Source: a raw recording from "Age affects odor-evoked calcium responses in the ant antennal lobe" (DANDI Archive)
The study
The authors image the antennal lobe of living clonal raider ants (Ooceraea biroi) by volumetric two-photon microscopy during odour delivery, and ask whether odour coding differs between two-week-old, nurse-like and two-month-old, forager-like workers. Five general odorants and two alarm pheromones were given at 3% or 48% in paraffin oil.

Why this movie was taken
It is one of many recordings in that comparison, not chosen for what it shows: a 60-day-old worker, right antennal lobe, given 48% 3-hexanone (general odorant), triggered from 2.4 to 7.4 s. GCaMP6s in Orco-positive olfactory sensory neurons reports calcium in their axons in the glomeruli. Top row: mean of 4 planes 25-70 µm deep; bottom: mean of 4 planes 85-130 µm deep; other glomeruli are missed. Left: fluorescence, contrast set per row. Right: dF/F against the first 3 volumes (dark grey none, brighter a rise, black a fall). Up is lateral, right anterior, but the picture may be rotated or mirrored. 40 volumes, 1.21 s apart, 0 to 47.18 s; 0.385 µm per pixel. Planes were aligned in x and y only, so depth shifts can cause flicker or bright and dark mottling; slow dimming can be bleaching.

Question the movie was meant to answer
Does calcium change in the antennal lobe around the odour, and if so where, when and for how long?

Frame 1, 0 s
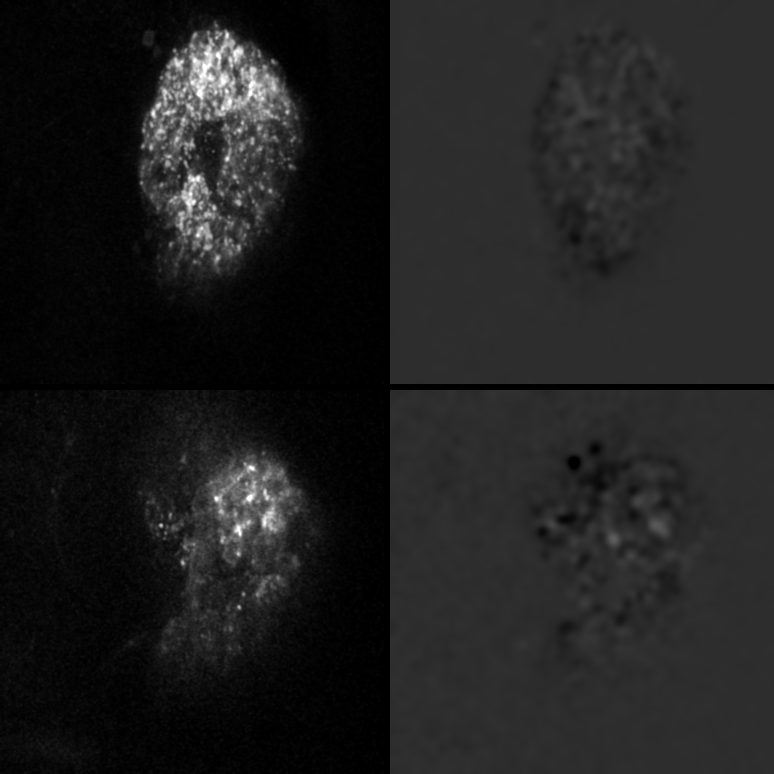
The axon terminals of olfactory sensory neurons fill this antennal lobe, the ant's first olfactory relay. From other work, each neuron generally uses one odorant receptor paired with Orco, and neurons sharing a receptor converge on one of roughly 500 glomeruli. When an odorant opens the receptor channels in the antenna, spikes travel down the axons, calcium enters the terminals, and transmitter drives projection neurons and local interneurons. GCaMP6s sits only in the Orco-positive sensory axons, so this movie reports the lobe's input rather than its output. The experiment will test which glomeruli 3-hexanone recruits, and for how long.

No odour has been triggered yet, and the axons appear to be at rest. In the shallow planes their terminals form a dense, speckled oval shell around a weakly labelled centre, probably a core of tracts and other neurites with few sensory endings. Deeper, a bright cluster sits at one side, with sparser terminals elsewhere. Resting brightness reflects axon density and indicator level as well as calcium, so it does not rank activity. The shallow dF/F is nearly flat; the deeper paired bright and black spots, measured against a baseline that includes this volume, look more like small depth shifts than glomerular firing, though spontaneous activity cannot be excluded.

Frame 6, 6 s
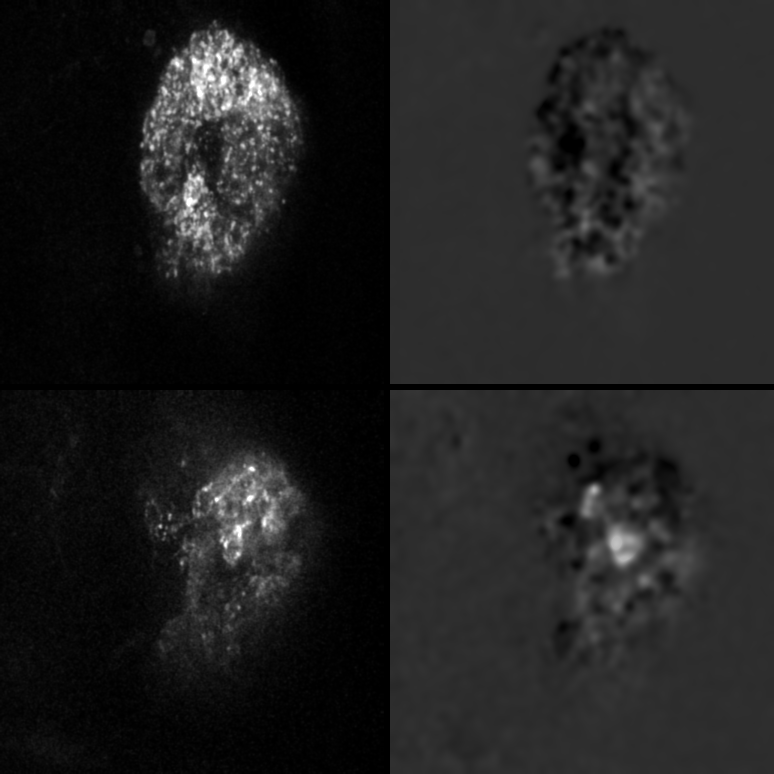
3-Hexanone has probably begun to drive a small subset of the olfactory sensory neurons, whose terminals are loading with calcium in the deeper lobe. A compact, glomerulus-sized patch at the edge of the bright cluster shows nothing clear at 3.6 s, a faint rise at 4.8 s and a strong one at 6 s, with raw GCaMP6s brightening too. A smaller, elongated patch on the cluster's flank joins at 6 s; it could be a second glomerulus or axons brought into focus.

The lag of over a second after the trigger probably combines odour travel to the antenna with the indicator's slow rise, so it is not the neurons' own latency. Such sparse input fits one-receptor-per-glomerulus wiring.

The shallow terminals show no matching focal rise, only spreading dark mottling. Two deep dark spots present at 0 s have returned in place, which points to depth movement rather than inhibition. That movement may add to the rises, but hardly explains the compact patch's size and growth.

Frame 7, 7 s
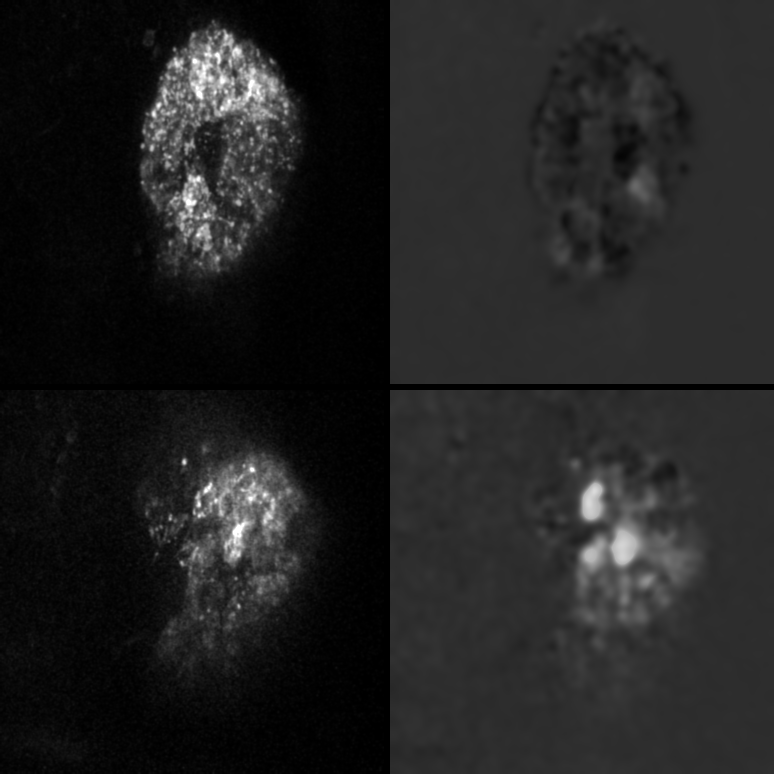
The 3-hexanone response is strengthening and widening, with at least three glomerulus-sized groups of sensory terminals now probably loaded with calcium in the deeper lobe. The first patch has become uniformly bright, the elongated one on the cluster's flank has risen sharply, and a third, weaker one has emerged beside the first. The two dark spots have vanished while these rises grew, so depth movement alone is a poor explanation; the elongated patch now looks more like a second responding glomerulus than refocused axons.

The staggered appearance may mean that receptors differ in sensitivity to this ketone, with the strongest-driven neurons crossing detection first. A fainter rise across the sparser terminals could be weak recruitment by the high dose, but out-of-focus light or residual movement could also produce it.

Most shallow terminals remain unresponsive. One faint focal rise near their edge could be another glomerulus, though a dark neighbour leaves movement possible. The odour trigger is still on, so persistence is untested.

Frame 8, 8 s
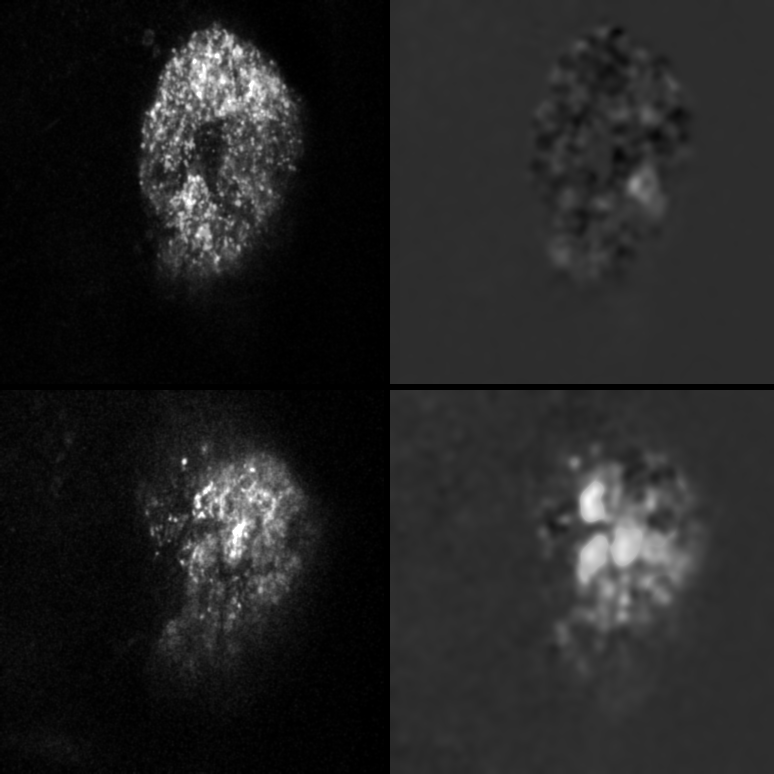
The sensory terminals keep accumulating calcium about a second after the odour trigger closed, and recruitment is now broad as well as strong. All three glomeruli are still climbing: the flank one has overtaken the first, and the late-joining patch has grown from a small spot into a full, elongated body about as strong as the first. Continued loading fits the delivery lag seen at onset: odour probably still reaches the antenna, and GCaMP6s decays slowly, so this does not yet show firing that outlasts the odour.

Weaker rises of roughly half the resting signal have spread through terminals beyond these patches, and over 40% of the labelled deep area is now at least a fifth brighter than at rest. Almost no deep terminals darken strongly and tissue outside the lobe barely brightens, so movement or scattered light alone is an unlikely cause. Many more sensory neurons are probably driven weakly by this high dose, although blur from the bright glomeruli must add some.

In the shallow lobe, the focal rise persists in place while the mottling around it changes, which makes a real responding glomerulus more likely.

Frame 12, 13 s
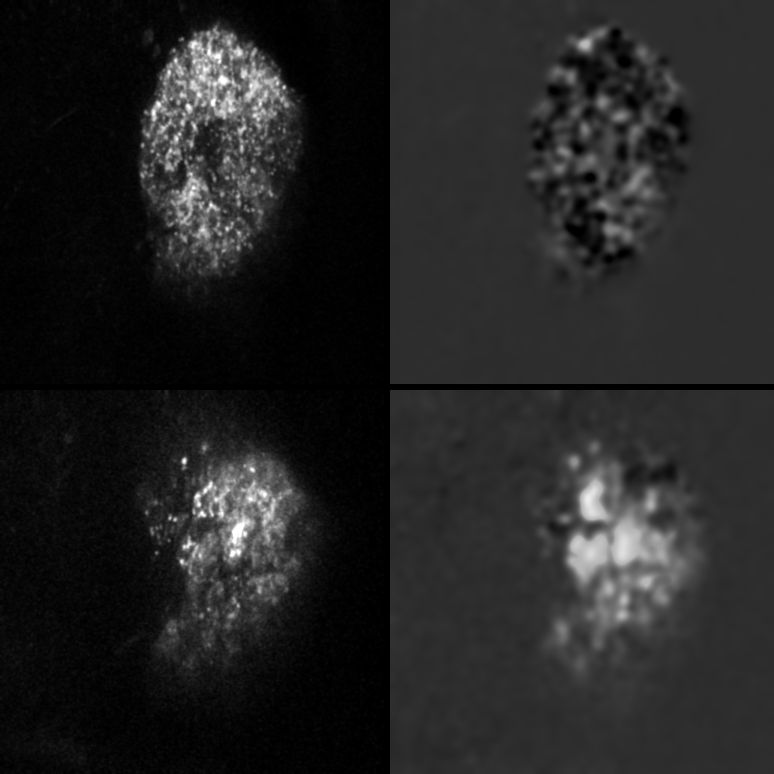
The sensory terminals in the deeper lobe still hold a strong calcium load nearly 6 s after the trigger closed. The first two glomeruli peaked near 10 s and have eased by only about 15%, and the weaker rise across the surrounding terminals holds almost level. GCaMP6s decay alone would probably have cut the signal more by now. Either the neurons keep firing, perhaps because concentrated ketone lingers around or inside the antennal sensilla, or calcium stays high in the terminals by itself: in flies, a 5 s odour raises calcium in these terminals for 40 s or more, partly through release from intracellular stores [PMC3226658]. This movie cannot separate those.

The late-joining patch is gaining a side lobe that behaves differently. It lags the main body, shows clearly by 10 to 11 s and is still climbing at 13 s, while the main body already eases. This is probably a neighbouring glomerulus with slower neurons; in another ant some glomeruli also reach their maximum only after the odour has ended [PMC2841603]. Terminals shifting in depth may contribute.

In the shallow lobe, the focal rise stays in place but is increasingly lost in growing mottling, so movement may be masking it.

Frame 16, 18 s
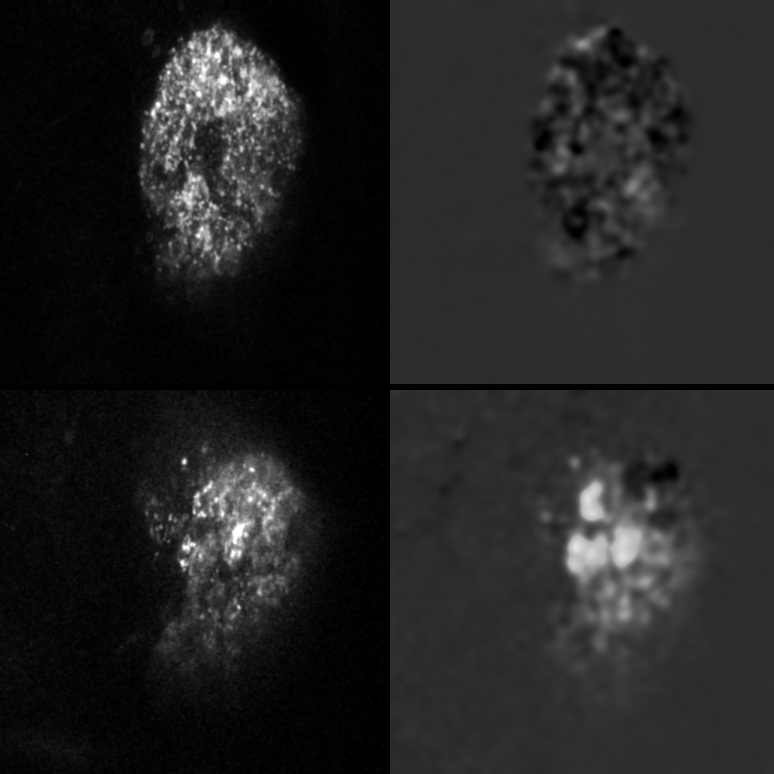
The strongly driven glomeruli no longer follow one time course almost 11 s after the trigger closed, so their inputs are probably ending at different speeds. The flank glomerulus has lost about 30% of its peak rise and the first about a fifth, whereas the side lobe beside the late-joining patch keeps loading and now matches its larger neighbour. A lobe still rising while its neighbours decline is hard to explain by a shared movement, which strengthens the case for a separate glomerulus with slow sensory neurons. All four remain far above rest, so calcium is still being supplied, whether by lingering ketone, by firing that outlasts the stimulus or by release from stores.

The weaker rise across the surrounding terminals declines only slightly. At 18 s two small outlying spots fade together, as labelled axons leaving the focal plane would; the main patches survive that change, so they are the most trustworthy responses.

The shallow mottling also softens, which suggests that the tissue is moving back toward its baseline depth. The focal rise is still in place there at about a fifth above rest, which favours masking by movement over early recovery.

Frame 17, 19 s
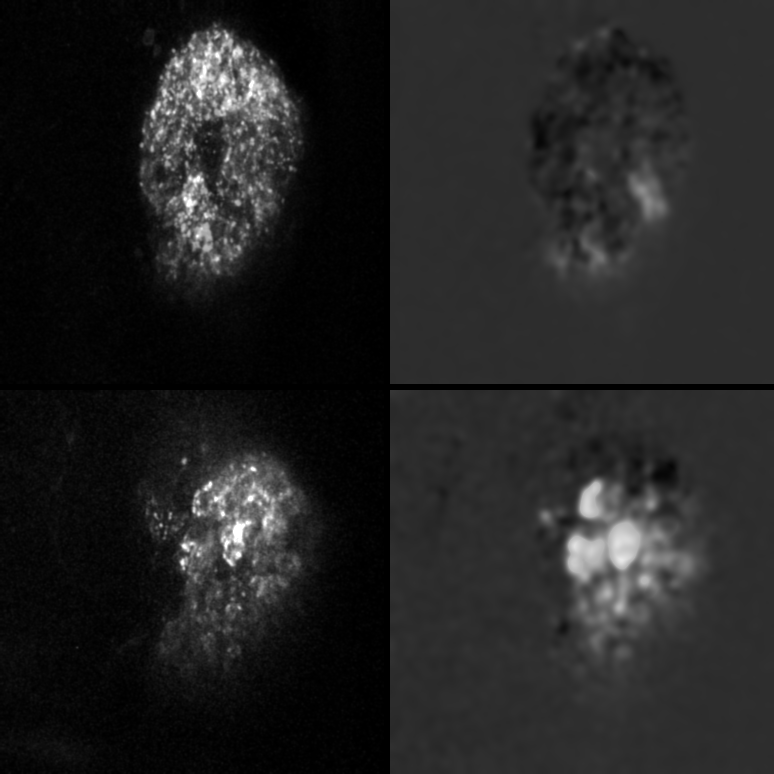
A shallow group of sensory terminals now shows a clear calcium load about 12 s after the trigger closed, so the 3-hexanone input probably is not confined to the deeper lobe. Much of the shallow mottling clears between 18 and 19 s, leaving the focal rise as a compact, elongated, glomerulus-sized patch at the lobe's edge, nearly half above its resting signal. Movement would be expected to pair it with a dark neighbour; instead it sharpens as those spots fade, so the tissue has probably come back near its baseline depth and unmasked a lasting response. Two fainter rises at one end of the shell could be weaker glomeruli or light from deeper terminals, and need to persist to count.

The deep glomeruli remain strongly loaded, but the same movement changes how they are sampled. The first brightens slightly and the flank one dims within a single volume, while two small spots nearby turn from bright to dark, as displaced axons would. The side lobe hardly changes, so its slow rise was not produced by depth.

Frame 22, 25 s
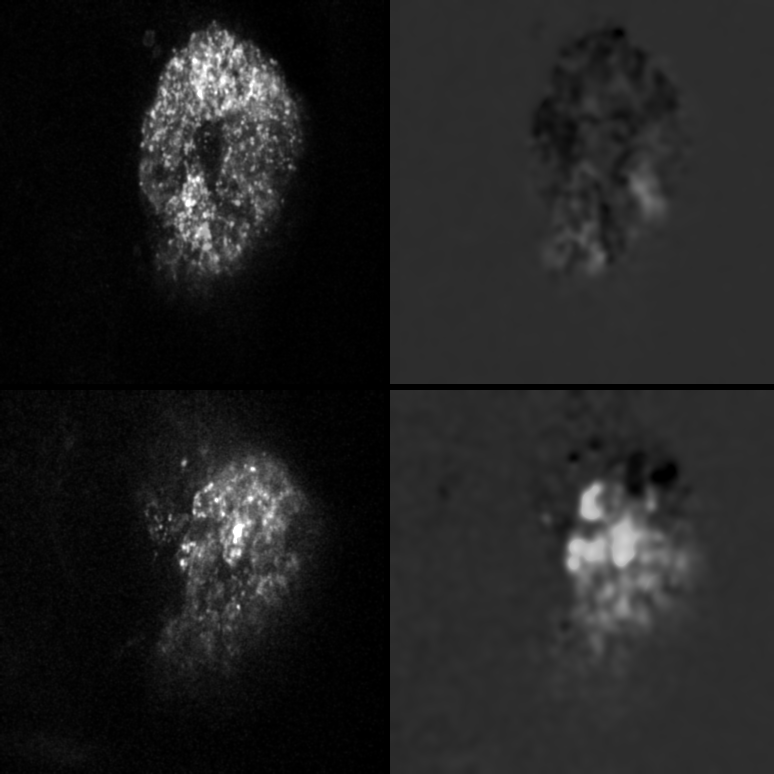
Most responding sensory terminals are now losing calcium slowly, but the strongly driven glomeruli still carry a clear load 18 s after the trigger closed. Between 19 and 25 s the first loses about a quarter of its rise and the two-lobed patch roughly a fifth at its side lobe, with its lower bulk thinning. The weaker rise across the surrounding terminals also shrinks. The flank glomerulus, which fell earlier, has levelled off at about half its peak. Less ketone at the sensilla, or firing or store release that is running down, would give such gradual declines at different rates.

Movement is also involved: dark spots among the outer terminals deepened to about 23 s and only partly eased afterwards, so some of the changed outline may be terminals leaving the imaged depth rather than losing calcium.

The shallow glomerulus falls by about 40% but stays in place through another bout of mottling at 23 s. Shallow alignment is as good at 25 s as at 19 s, so this looks like true recovery. The fainter rises at the end of the shell persist and decline alongside it, which favours weak responses over movement, though their shape keeps changing.

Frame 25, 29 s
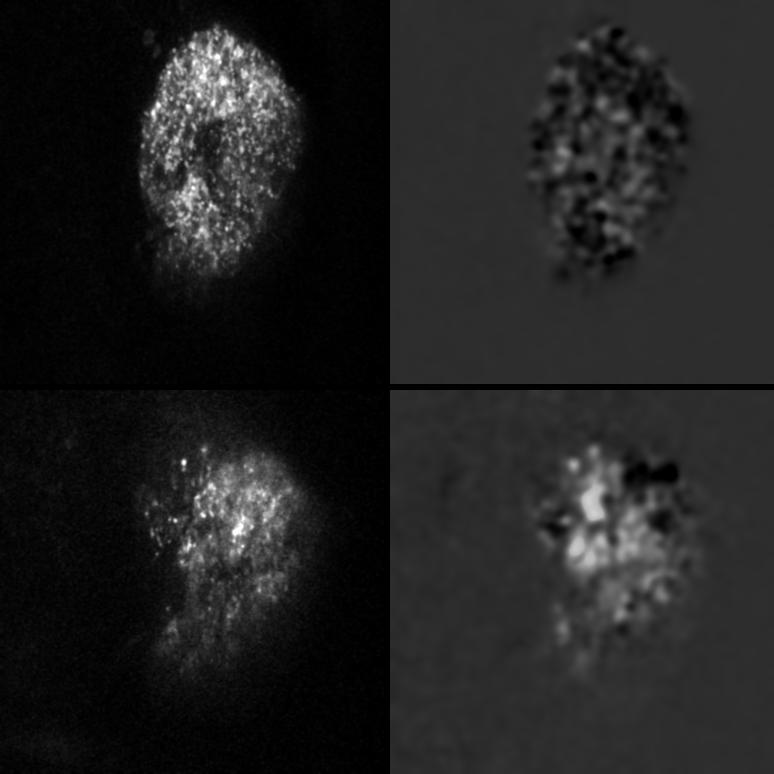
The sensory terminals were already losing calcium before the lobe probably shifted in depth between 28 and 29 s, so two causes have to be kept apart. By 28 s the first glomerulus had lost more than a third of its rise at 19 s, and the two-lobed patch and the weaker surrounding terminals had also declined smoothly. One volume later the first patch abruptly breaks into weak fragments, dark mottling spreads through both depth ranges and the raw speckle of axon terminals rearranges; GCaMP6s clearing would dim a glomerulus smoothly. Two small spots beyond the flank glomerulus, dark at 25 s, are now bright, as expected if labelled axons moved into focus. The two-lobed patch changes outline but loses little more than its earlier trend predicts.

The flank glomerulus stays strong through the shift, at about half its peak, which suggests that calcium is still raised there almost 22 s after the trigger closed.

The shallow glomerulus had faded to about a tenth above rest by 28 s, before the mottling returned and with the tissue still close to its baseline depth. Its neurons' input has therefore probably ended, ahead of the deep ones.

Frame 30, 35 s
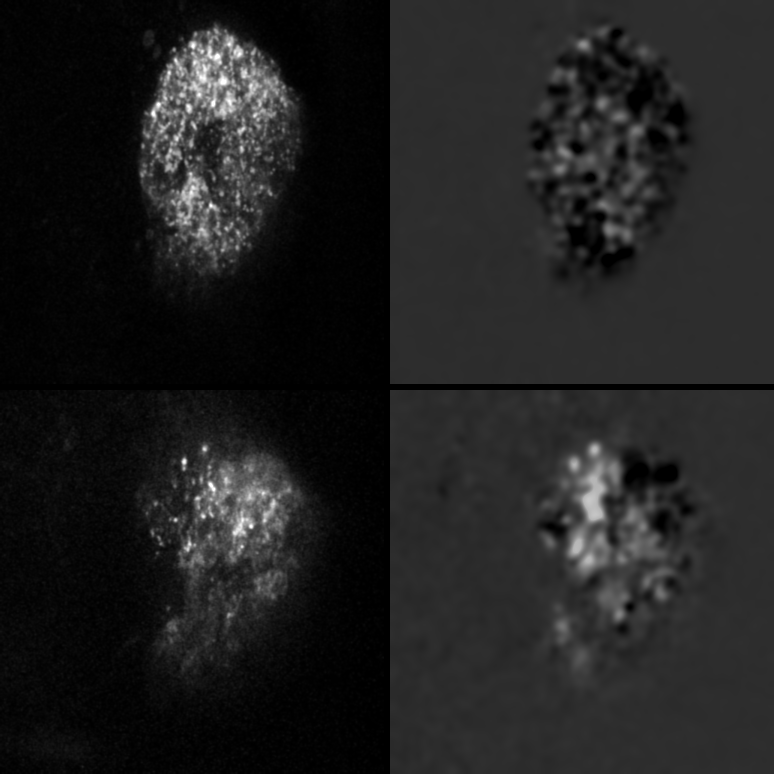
The lobe has settled at its shifted depth, and within that steadier view the sensory terminals are losing calcium slowly and unevenly. From 29 to 35 s the remnants of the first glomerulus lose about half of their rise, the two-lobed patch loses nearly a third, and the weaker rise across the surrounding terminals falls to less than a fifth above rest, with raw GCaMP6s dimming too. These declines continue those seen before the shift, which fits falling input better than the abrupt break at 29 s did, though continued drift or bleaching could contribute.

The flank glomerulus remains strong nearly 28 s after the trigger closed, close to the level it has held since about 20 s. Its bright area now extends toward the two small spots, which have sharpened. Fresh recruitment this late without odour is unlikely; labelled axons moving into focus probably explain that growth and weaken the patch as a measure of sustained calcium.

The shallow response, which had nearly faded before the shift, does not return. Its terminals now show darker, coarser mottling, most likely movement with some bleaching, so any small remainder is hidden.

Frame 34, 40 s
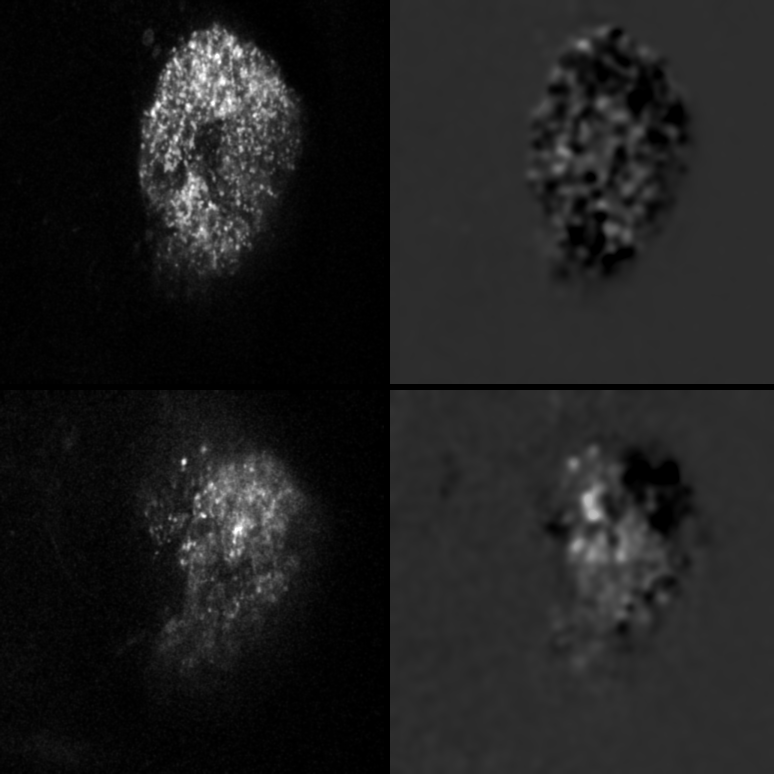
The deep sensory terminals change little until 38 s, then the lobe probably shifts again, so the abrupt shrinkage of the flank glomerulus at 39 to 40 s is not by itself a clean recovery. Within two volumes its bright area contracts to a small core and the two spots beyond it fade together, while the raw axon speckle changes across the deep planes. Axons of several receptor types would hardly stop at once this late.

This time the tissue moves back: the speckle at 40 s resembles that at 28 s, just before the earlier shift, and those two moments can be compared. Across those 12 s the flank rise falls by nearly a third, the two-lobed patch by about half and the first by more than half, while the weaker surrounding terminals have come within about a tenth of rest. Calcium has therefore probably fallen in all of them, with the flank slowest.

A faint diffuse rise lies across the cluster, inside the border the responding patches have had since 8 s, so it is more likely their remainder than new odour input. The outer terminals keep darkening, probably by drift or bleaching. The shallow terminals show mottling but no focal response.

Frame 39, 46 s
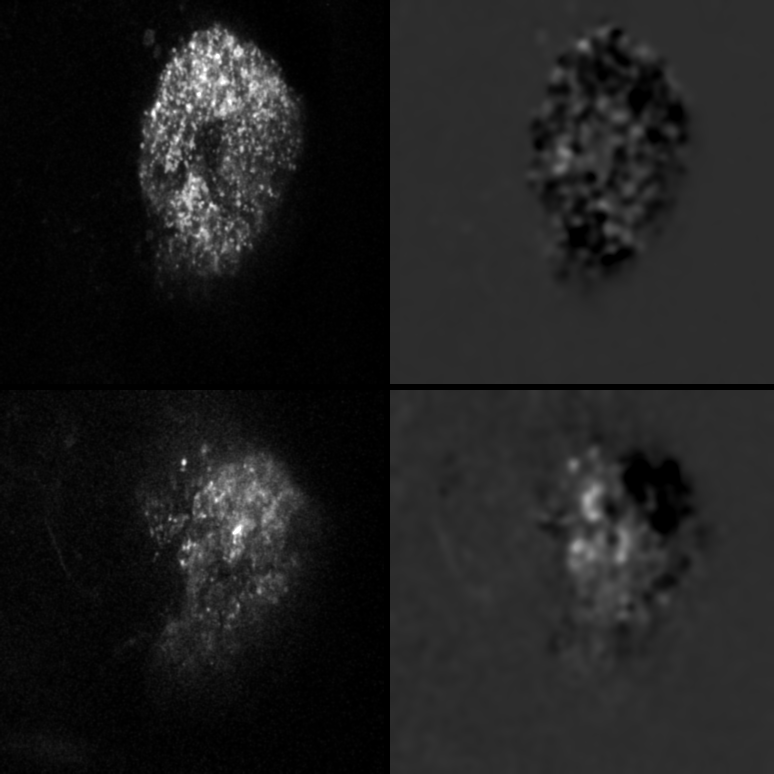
The flank glomerulus probably still holds some calcium almost 39 s after the trigger closed, but its signal is shrinking. The compact core lasts to 42 s, then becomes a thinner, dimmer crescent with a dark spot in its hollow, at under half above rest. Falling input could hollow it this way, though small drift in depth can reshape it too. The first and two-lobed sites keep weaker rises that break into small spots and change shape, and no new odour-like recruitment appears. The broad, weaker rise that covered the surrounding terminals from 8 s has now essentially gone, so those neurons' input has probably ended.

The shallow terminals are informative. Their dark mottling eases through 44 to 45 s and returns at 46 s, which irreversible bleaching cannot do, so movement dominates there. When similar easing came at 19 s, it unmasked the responding glomerulus; at 45 s no comparable patch appears. The shallow glomerulus has therefore probably lost its load, in keeping with its fading by 28 s.

